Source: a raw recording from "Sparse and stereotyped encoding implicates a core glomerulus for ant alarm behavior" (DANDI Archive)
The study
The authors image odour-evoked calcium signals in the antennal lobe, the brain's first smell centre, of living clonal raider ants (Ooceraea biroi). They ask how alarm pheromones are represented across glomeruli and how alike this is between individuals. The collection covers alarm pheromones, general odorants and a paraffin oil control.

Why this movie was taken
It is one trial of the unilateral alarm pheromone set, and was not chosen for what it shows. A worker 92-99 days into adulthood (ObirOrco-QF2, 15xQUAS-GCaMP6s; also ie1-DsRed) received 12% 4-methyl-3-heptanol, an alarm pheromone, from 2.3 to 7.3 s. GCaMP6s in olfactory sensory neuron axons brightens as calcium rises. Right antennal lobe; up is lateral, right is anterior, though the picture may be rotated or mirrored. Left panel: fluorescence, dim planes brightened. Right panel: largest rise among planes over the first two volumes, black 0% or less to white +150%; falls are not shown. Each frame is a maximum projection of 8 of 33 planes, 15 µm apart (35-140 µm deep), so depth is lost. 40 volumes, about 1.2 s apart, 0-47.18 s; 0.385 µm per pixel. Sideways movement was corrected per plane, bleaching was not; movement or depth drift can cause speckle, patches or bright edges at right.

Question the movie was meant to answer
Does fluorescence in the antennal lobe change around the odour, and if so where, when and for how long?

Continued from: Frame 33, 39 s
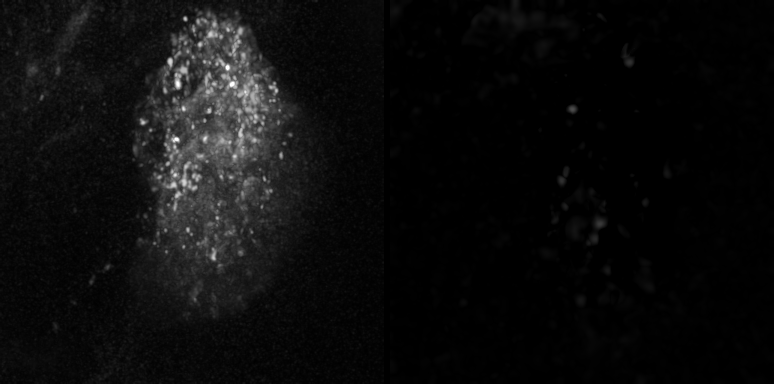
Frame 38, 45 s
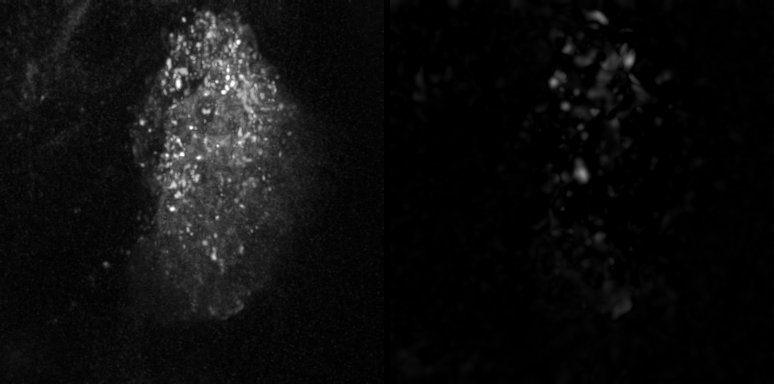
The medial-tip axons probably still hold some raised calcium about 38 s after nominal odour offset, so the loss at 39 s did not mark the end of the response. The patch returns with its folded neuropil at 40 s, strengthens at 41 s, disappears at 42 and 44 s as those folds lose definition, and is back at 45 s, though weaker than at 41 s. Renewed spiking is an unlikely cause of such switching; the terminals are probably moving in and out of the sampled depths. With the folds clear at 41 s, the rise equals that at 36 s, so what remains is a weak, slowly changing tail. Uncorrected bleaching hides some of it and displacement could supply some, so its end cannot be timed.

The anterior rise does not recover, even when a rounded outline is visible near its place at 40 s. Its calcium has probably cleared.

The spot just posterior of mid-lobe flares at 42 and 45 s and vanishes between, alongside ragged lateral rises and rearranged puncta, again favouring movement over late odour input.

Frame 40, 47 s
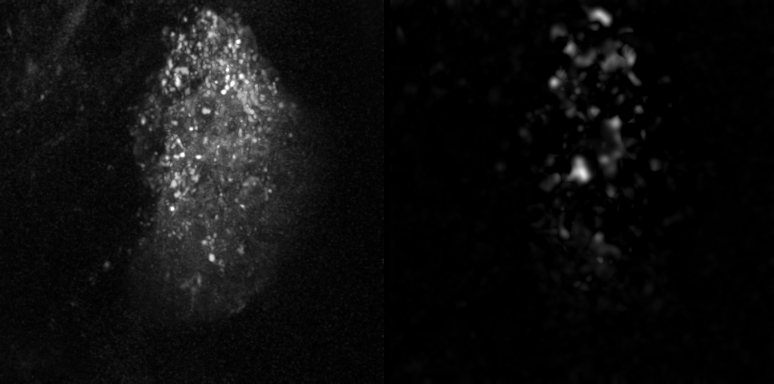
The medial-tip axons end the trial with no clear calcium rise, about 40 s after nominal odour offset, but loss from the sampled depth is likelier than final clearance timed to this moment. Their patch is weak and diffuse at 46 s and gone at 47 s as the folded neuropil beneath it fades, the same pairing seen at 42 and 44 s.

The spot just posterior of mid-lobe becomes the brightest rise at 46 s and holds at 47 s, together with a bar anterior of it and many lateral flecks. New pheromone input this late is improbable, so the brain has probably settled briefly at a displaced depth. A rounded outline is clear near the anterior rise's place without a matching rise, so that response has probably ended.

Overall, this trial supports input to one or two medial-tip glomeruli, beginning around 8 s, strongest at 17-18 s and declining from about 22 s to a weak tail. A second, anterior response is likely, appearing by 11 s, steady to 27 s and gone by about 39 s. Widespread recruitment is not evident, though movement could hide weak responses.

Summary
In the clonal raider ant's antennal lobe, Orco-dependent sensory neurons from the antenna end in glomeruli, where spikes let calcium into their terminals and GCaMP6s brightens. At rest (0 s), these axons show grainy baseline fluorescence. During the 4-methyl-3-heptanol pulse (2.3-7.3 s), no calcium rise is convincing. By 8 s, a compact, glomerulus-sized patch of axons brightens at the medial tip. It builds to its strongest at 17-18 s, declines gradually from about 22 s, is weak by 30 s, and leaves a faint tail that comes and goes with its folded neuropil until 45-46 s. A second, anterior rise appears by 11 s along the rim of a rounded outline, holds from about 17 to 27 s, then fades and is gone by about 39 s with the outline still visible. Recurrent shifts in brain depth make other patches come and go across the lobe, including a mid-lobe spot first seen at 4 s. The movie cannot distinguish lingering odour, continued spiking and slow calcium removal.

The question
Yes, in two places. The best-supported rise is at the medial tip, probably one or two glomeruli, from about 8 s to at least 36 s, strongest at 17-18 s. The anterior rise is a likely second response, from 11 s to about 36 s. Both brighten and fade more than the rest of the lobe, and neither follows the depth shifts as the lateral and mid-lobe patches do, which are prominent at 47 s and probably movement. At the tip, matching folds at 22, 28 and 36 s give progressively weaker rises, so the decline is real, but depth changes the strength of single volumes and uncorrected bleaching hides part of the tail, so its end cannot be timed. A small posterior spot (19-21 s) and a bar lateral of mid-lobe (17-28 s) remain unproven. So few sites fit earlier work in this ant, where alarm pheromones activate only a few of about 500 glomeruli (PMC11265976).

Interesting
1. Both rises begin around or after the nominal end of the pulse and far outlast it. Slow delivery and lingering odour, prolonged receptor-neuron firing or slow terminal calcium clearance could explain this; lasting displacement is less likely. Confidence is moderate to good. Measure odour at the antenna and record antennal spikes, with a calcium-insensitive reference and paraffin oil trials.

2. The anterior rise is crescent-shaped over a rounded outline (19 s). Sensory terminals might be concentrated in the glomerular rim, which sensory axons penetrate in hornets (PMC5469875), though depth alters the shape. Confidence in the response is fair, in the rim explanation low. Another worker given 4-methyl-3-heptanone showed a long rise at a similar place; whether it is the same glomerulus is unknown. Label axons and synapses in fixed brains, and repeat imaging with finer depth steps and three-dimensional registration.

3. The brain repeatedly revisits similar depths, as matching puncta at 30 and 35 s showed. Muscle contraction or breathing could drive this; a link to alarm is speculative, since shifts begin by 2 s. Movement is likely, its cause unknown. Film the body during imaging and compare movement before odour, and between pheromone and paraffin oil.

